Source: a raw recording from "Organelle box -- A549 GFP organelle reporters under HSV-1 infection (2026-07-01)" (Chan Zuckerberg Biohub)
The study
Live A549 human lung adenocarcinoma cells, each well carrying one GFP-tagged organelle marker, are left uninfected or infected with mCherry-tagged herpes simplex virus 1 (HSV-1) at MOI 3 and imaged on a spinning-disk confocal.

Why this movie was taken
It is one of 16 fields from infected well B3; 9 uninfected fields come from well A3. It was not chosen for what it shows and may be uneventful. Four panels show one field. Top left: GFP-tagged SLC3A2, a plasma membrane marker (maximum projection, which may not span the cells' whole depth). Top right: label-free phase, one plane. Bottom left: the virus's mCherry, which fills infected cells, one plane. Bottom right: Hoechst (DNA), one plane. There are only 7 frames, at 0, 3, 6, 9, 12, 15 and 18 h after virus was added; cells can move, divide or detach unseen between them. Scale 0.351 µm per pixel. Fluorescence is reduced in size and shown at fixed contrast with gamma 0.7; the brightest parts can saturate. Bleaching, drift and focus are not corrected. Fields of one well may overlap and are not independent replicates.

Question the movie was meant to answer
What, if anything, changes in the plasma membrane marker, cell shape, nuclei and viral mCherry signal over 18 h after virus is added, and when?

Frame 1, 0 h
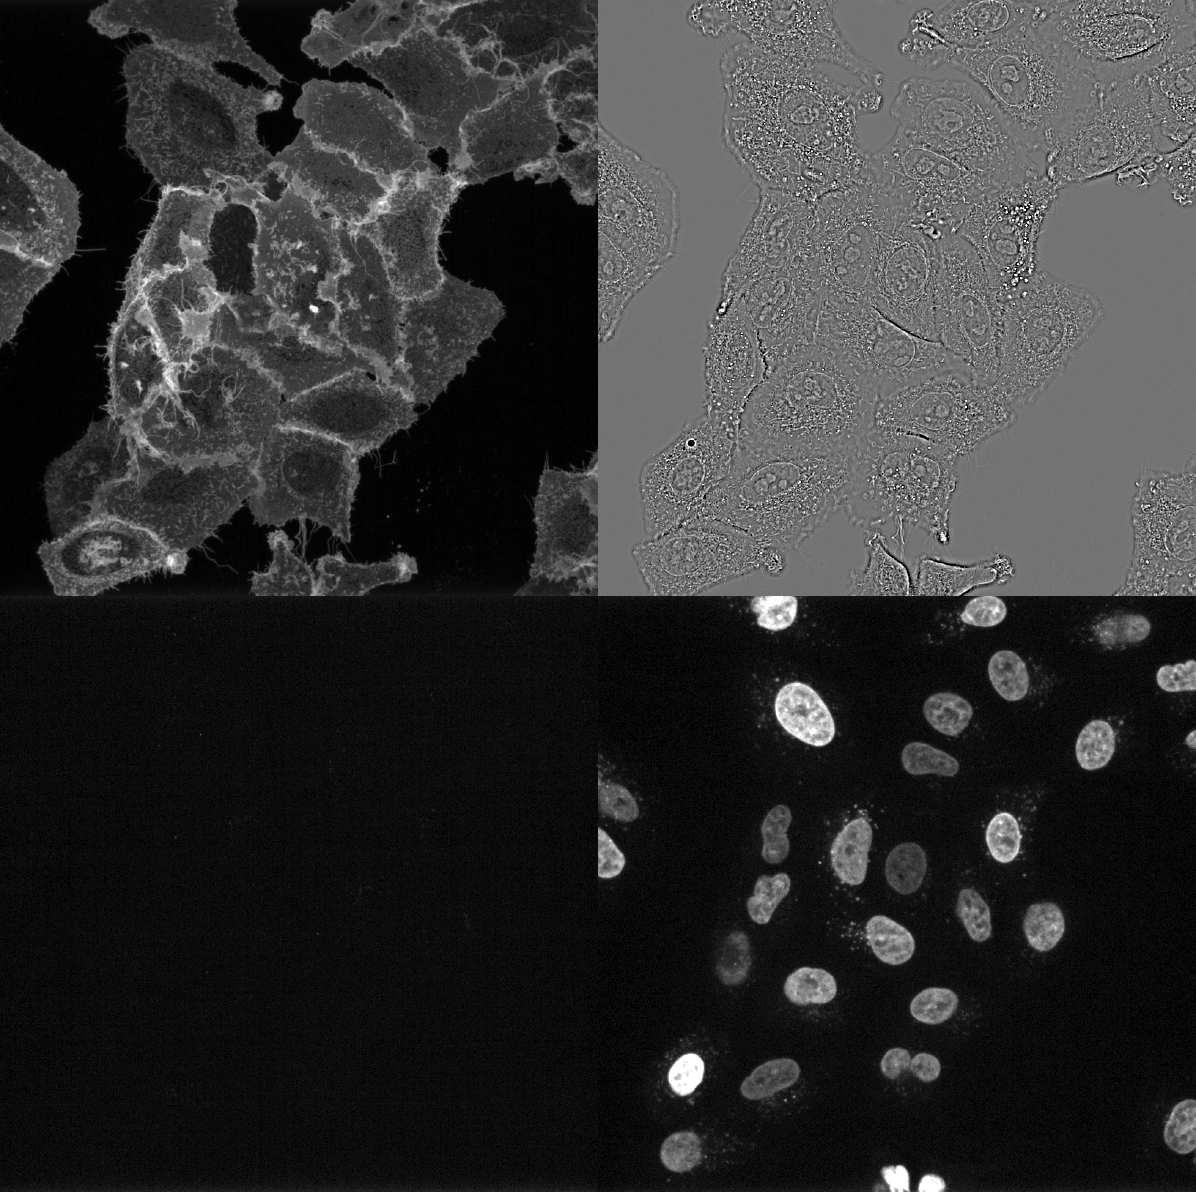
These A549 cells are flat lung carcinoma cells growing as a loose epithelial island, and at 0 h they are still in their pre-infection state. SLC3A2 (CD98 heavy chain) is a single-pass membrane protein that carries amino-acid transporters such as LAT1 to the cell surface and binds integrin β-subunits, so its GFP tag traces the plasma membrane. It lights the contacts between neighbours, where two membranes meet and ruffle, along with fine filopodia and retraction fibres at free edges and short surface projections over the cell bodies. One cell in the island is nearly dark, probably a low expresser.

Phase shows spread cells with clear nucleoli, and Hoechst shows mostly smooth, oval nuclei with textured chromatin; a few are lobed or paired. Faint Hoechst specks beside some nuclei are probably dye held in lysosomes, though mitochondrial DNA is possible.

In other work, HSV-1 fuses with the cell, sends its capsid along microtubules to a nuclear pore, and builds replication compartments that push host chromatin aside. The mCherry must be made from the viral genome, so its absence here means no detectable viral expression yet, and says nothing about whether virions have bound. At MOI 3, about 95% of cells should receive at least one infectious particle if these are spread at random.

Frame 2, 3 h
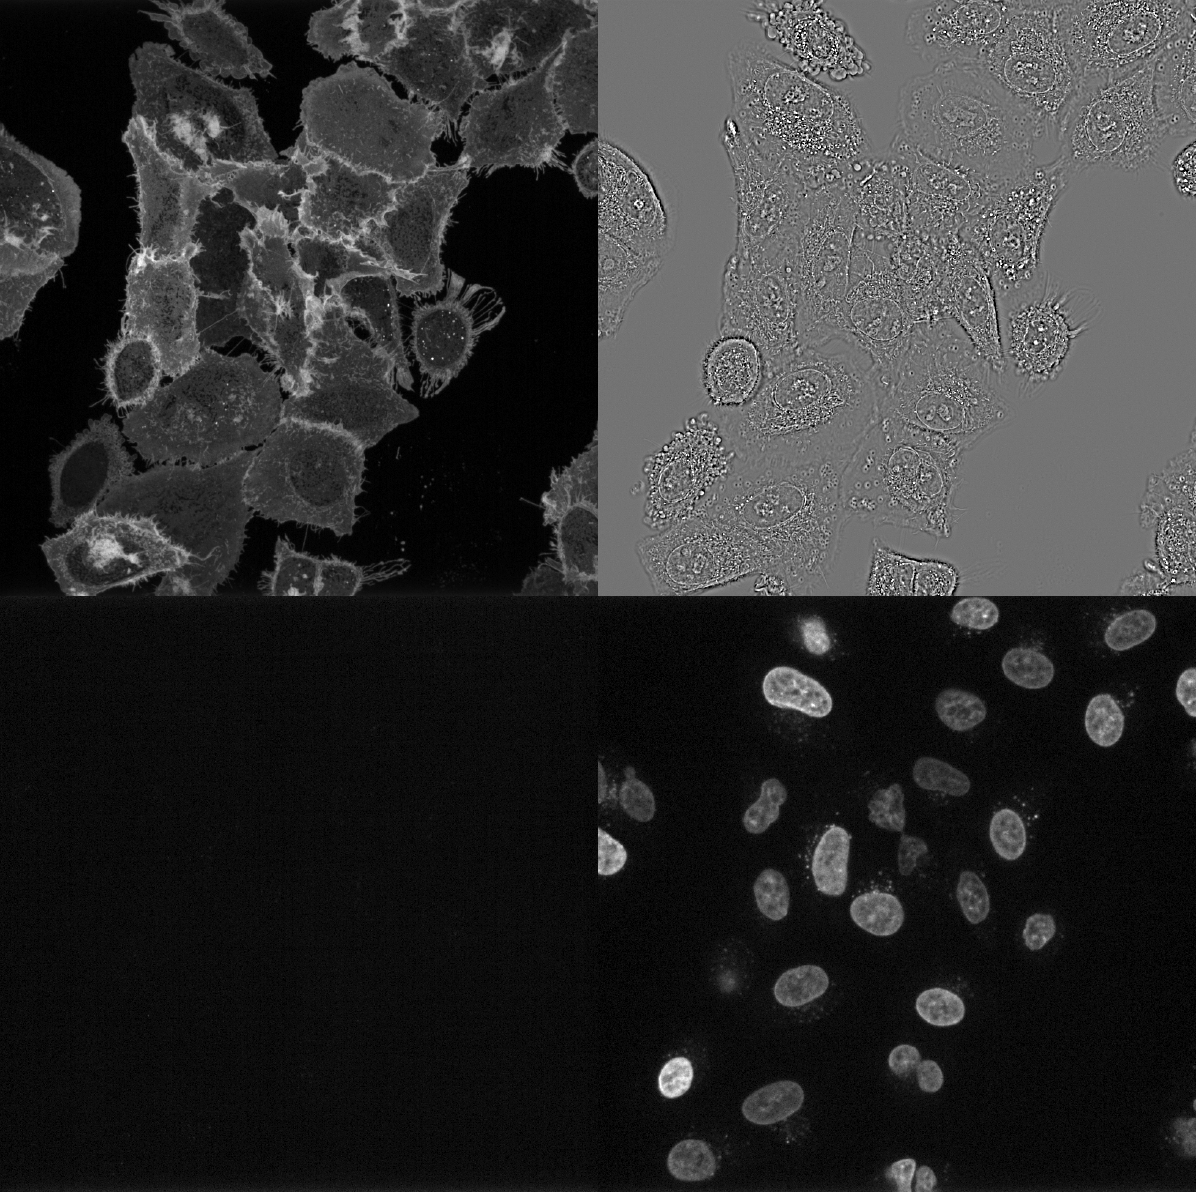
Some cells at the edges of the island have pulled in and partly detached between 0 and 3 h, before any mCherry is detectable, while most of their neighbours stay flat. One formerly broad edge cell is now compact, tethered by SLC3A2-lined retraction fibres, and its nucleus is smaller and wrinkled. Another has rounded and its Hoechst signal is dim and blurred, probably because the nucleus has lifted out of the single plane. Two more have shrunk and are covered in round membrane blebs. Contracting actomyosin and loosening integrin adhesions probably drive this. HSV-1 is known to round cells and break their contacts (PMC10317221), though that was scored hours later in infection. Two uninfected fields spread by about a tenth over the same 3 h while this island gained no area, a hint of an early viral effect; but uninfected and pre-infection fields also hold single rounded or blebbed cells, so migration, stress or, for the smooth round cell, approaching mitosis could contribute.

Near the centre, two dim, angular nuclear bodies seem joined at a tip where one dim oval nucleus lay, suggesting an unseen division or a pinched nucleus. Most nuclei keep textured chromatin, with no clear sign of replication compartments. SLC3A2 still marks contacts, with new bright patches over a few cells, either surface ruffles or internal pools in this projection.

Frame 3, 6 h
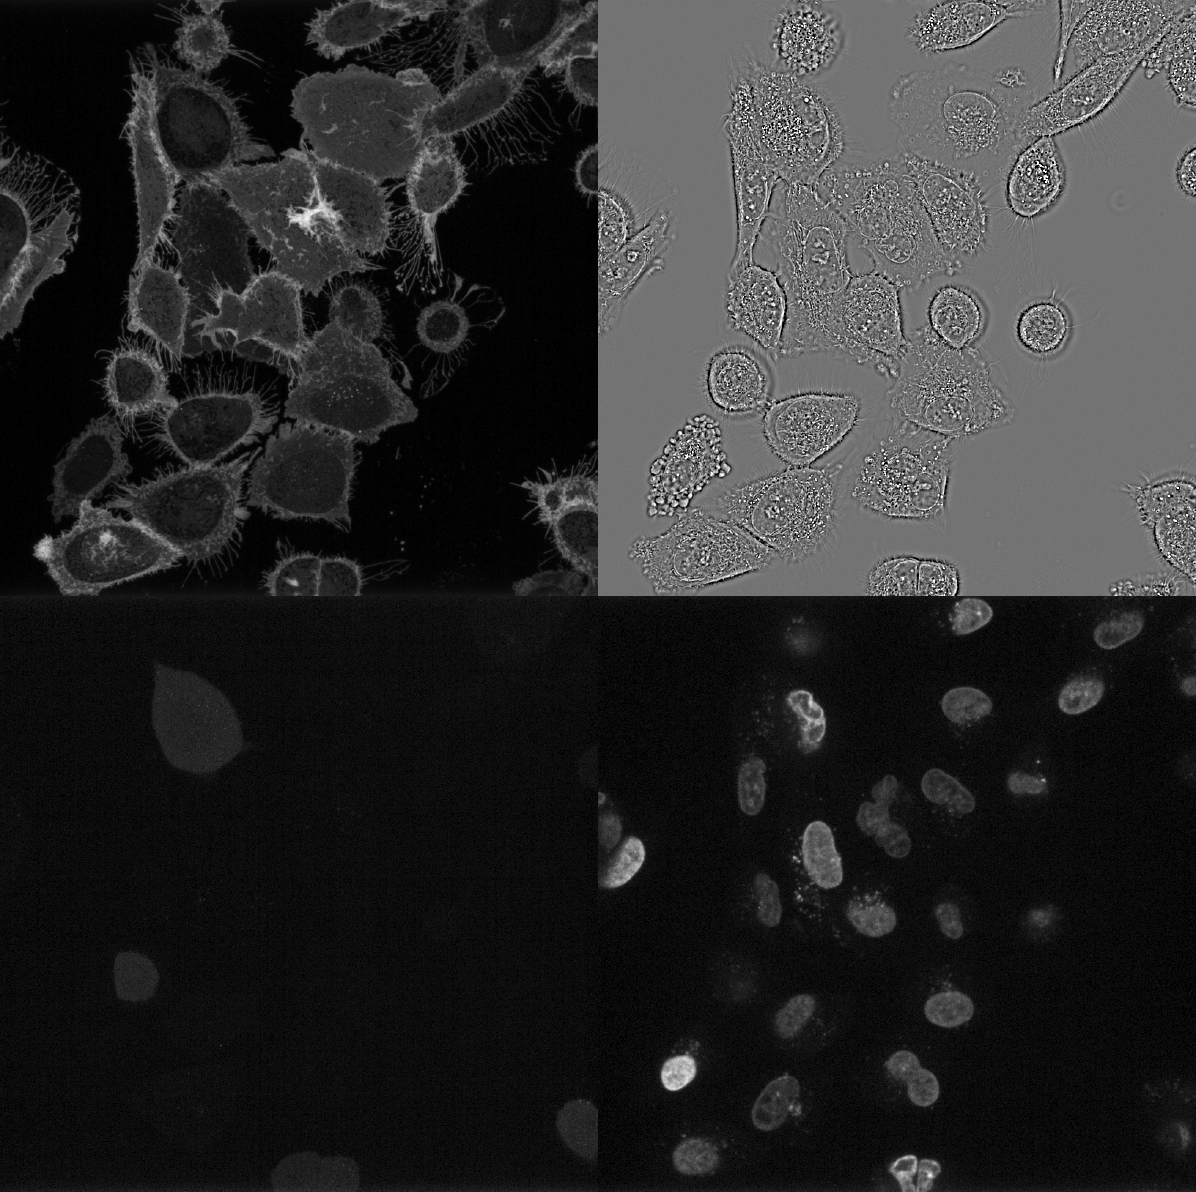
Infection is now visible: viral genomes are being expressed in a minority of cells, and retraction has spread through the island. mCherry fills about four or five cells, including the large upper-left cell and a joined pair at the lower edge, with a few more just above background. In the first two places chromatin has moved to bright nuclear rims around dark interiors, consistent with replication compartments displacing it. The smooth round cell from 3 h is also mCherry-positive and still round, so infection now explains it better than mitosis.

Many mCherry-negative cells have pulled in too, opening gaps crossed by SLC3A2-lined retraction fibres. Uninfected fields kept spreading over the same hours, so retraction of the whole island, including cells below mCherry detection, is probably a response to the virus. SLC3A2 still lines surfaces, but its signal within cells has dropped by about a third since 3 h, against about a tenth or less in uninfected fields. Halted synthesis or removal of the protein could cause this, and upper membrane missed by the projection could add to it in rounded cells. One central contact has gathered bright, folded membrane.

The central nuclear bodies now form a lobed cluster, making a misshapen nucleus likelier than separating daughters.

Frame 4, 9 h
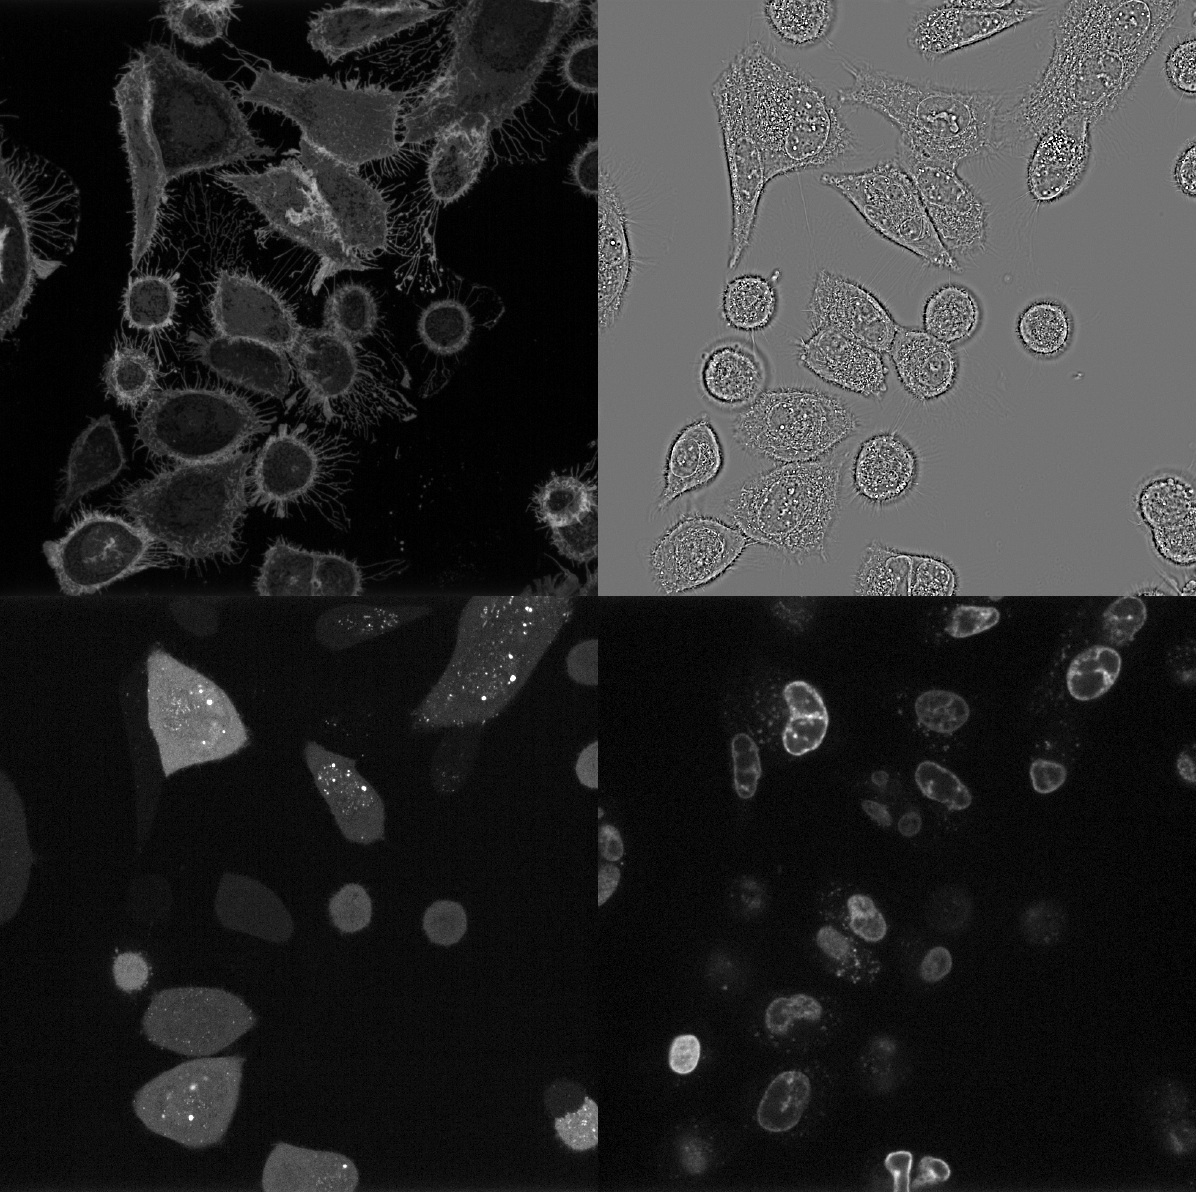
Viral gene expression has now spread to most of the island and risen sharply in cells already positive, such as the large upper-left cell. About 20 cells contain mCherry, at very different levels, as expected if genomes begin expression at different times. Two compact cells without clear mCherry at 6 h are now positive, so at least some early retraction preceded detectable expression in infected cells. Two newly rounded cells near the lower centre still lack it.

Two upper-right neighbours have probably fused. At 6 h a bright SLC3A2 border separated a broad, faintly mCherry-positive cell from a narrow, mCherry-negative one. Now that border is gone and mCherry is even across one cytoplasm holding both nuclei, whereas the large upper-left cell and its narrow neighbour keep a roughly tenfold step. HSV-1's gB, gD and gH/gL are sufficient for cell-cell fusion (PMC10892784), but overlap is not excluded. 

More nuclei have bright chromatin rims and dark interiors, fitting expanding replication compartments. Bright mCherry puncta in several cells could be lysosomal or aggregated protein, or assembly sites if the tag is fused to a virion protein.

SLC3A2 keeps dimming but still outlines cells and retraction fibres. Both blebbed cells have smoothed: the upper one is now mCherry-positive, and the lower-left one, still negative, has become a narrow teardrop, so the blebbing was reversible. The central mCherry-negative cell's nuclear lobes now appear separate, although thin links could lie outside the plane.

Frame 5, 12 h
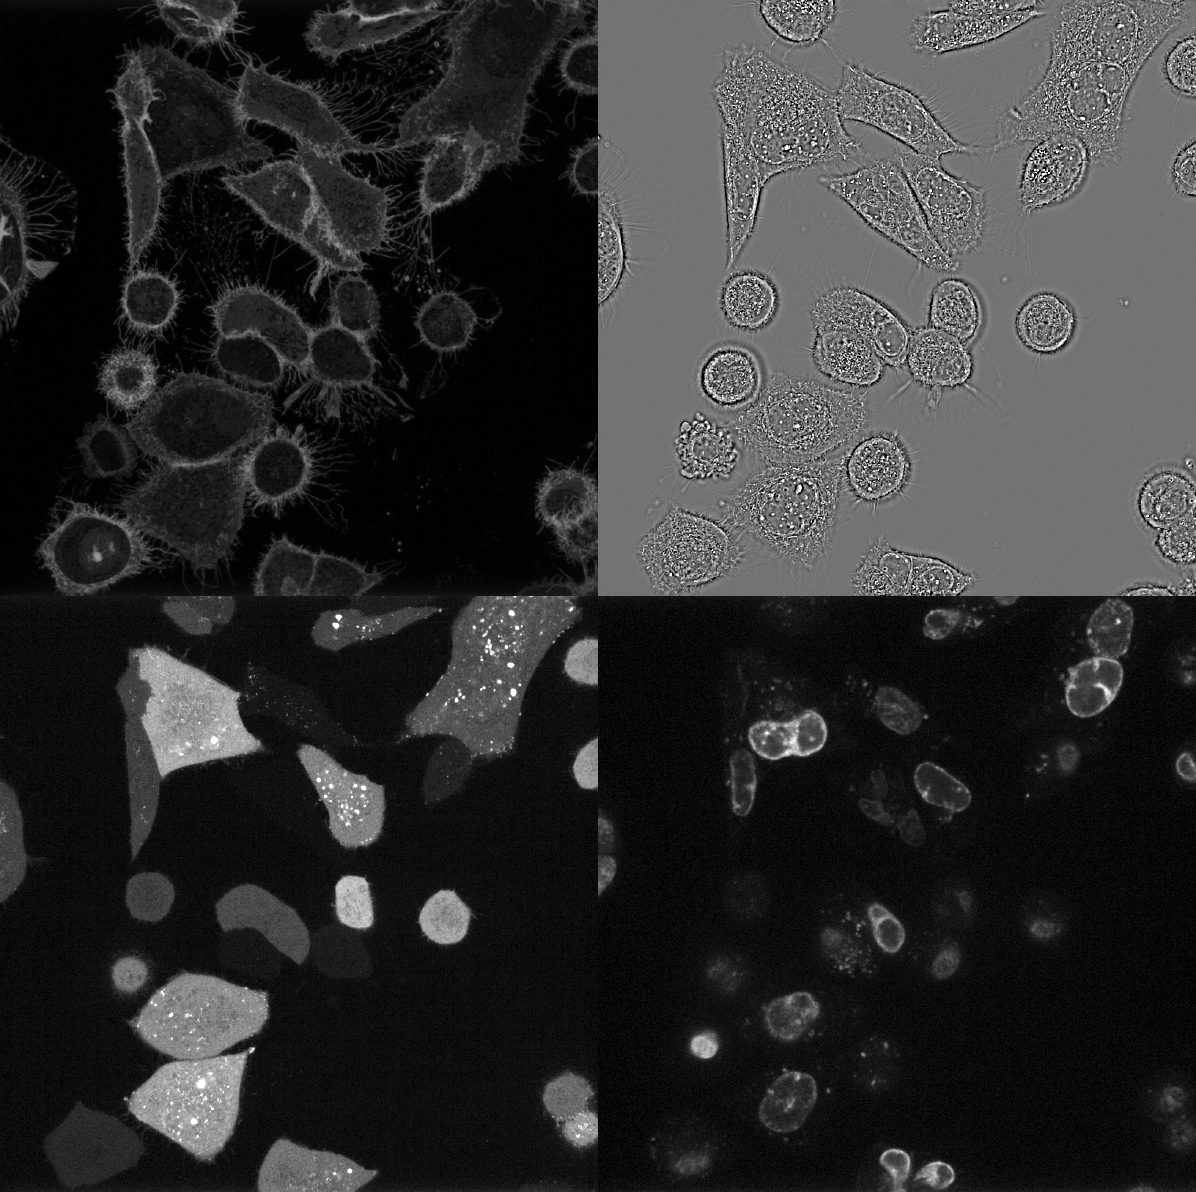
Viral gene expression is still building, and cells that were barely positive or dark at 9 h have joined in, including the narrow cell against the large upper-left cell, the round cell below it and the lower-left corner cell. Nearly the whole island is now positive, at different stages; one small round cell has not brightened. mCherry puncta have roughly doubled in number, some near the cell edge, fitting trafficked vesicles or aggregates without identifying virions. Another central nucleus now has a bright chromatin rim around a dark interior.

The mCherry-negative lower-left cell, a smooth teardrop at 9 h, is covered in blebs again, and its bright nucleus has shrunk to roughly half its 9 h cross-section. Early apoptosis is possible, but this cell has already blebbed and smoothed once, so another bout of cortical contraction, with the nucleus squeezed or lifted as the cell rounds, would also fit. Its infection status is unknown.

A broad upper cell has contracted into a spindle, and the folded membrane at the central contact has thinned. SLC3A2 still lines surfaces and fibres, but its signal within cells is now less than half its 0 h level. Uninfected fields imaged on the same schedule have not dimmed, so bleaching is an unlikely cause; infection more probably cuts its supply or removes it. In other cells HSV-1's vhs nuclease degrades about 30% of cellular mRNA per hour (PMC7925104).

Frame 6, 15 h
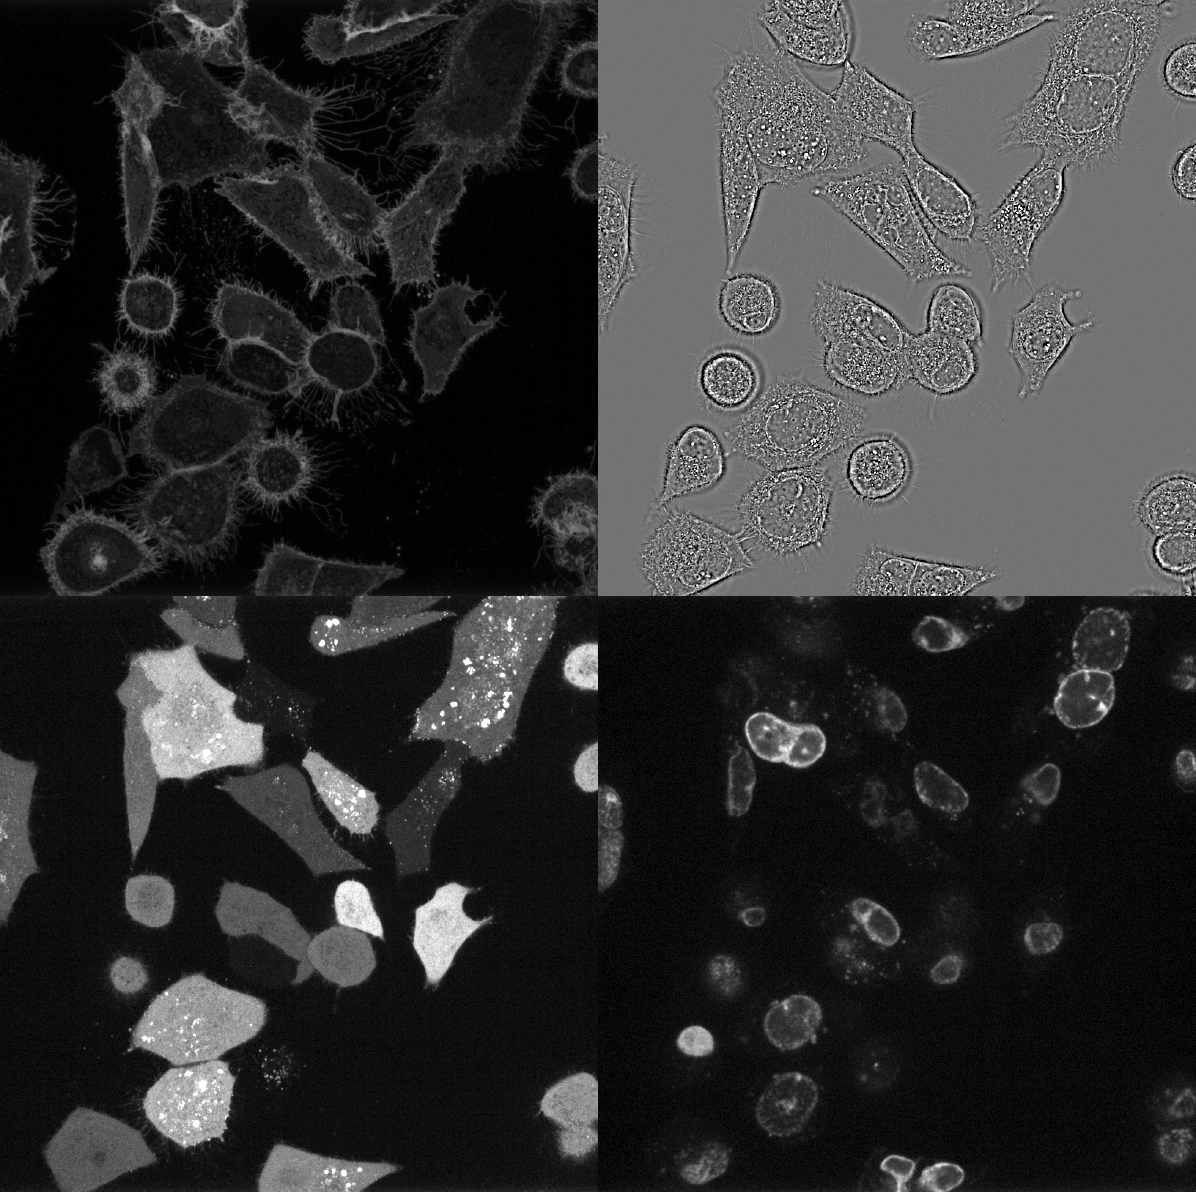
Rounding proves reversible even in cells making abundant viral protein. The isolated round cell on the right has respread into an angular shape while its mCherry rose further, and the compact cell under the large upper-right cell has elongated. They have probably rebuilt integrin adhesions and relaxed cortical tension. The blebbed lower-left cell is also smooth and teardrop-shaped again, still without mCherry, and its nucleus is less compact; this second recovery argues against terminal apoptosis so far.

Expression is still spreading: the central cell with the lobed nucleus has turned positive, and its round neighbour below has brightened sharply. The round cell that lagged at 12 h now contains mCherry puncta but almost no diffuse signal, so some puncta may be material taken up from neighbours.

In one upper-right nucleus, the chromatin partition has largely gone, leaving a bright rim around one dark interior, fitting merging replication compartments. It now abuts the second nucleus in the same, still undivided, mCherry-filled cytoplasm, as expected if the two cells fused. SLC3A2 still lines surfaces at well under half its starting level, but its decline has nearly stopped, and the folded central contact has smoothed.

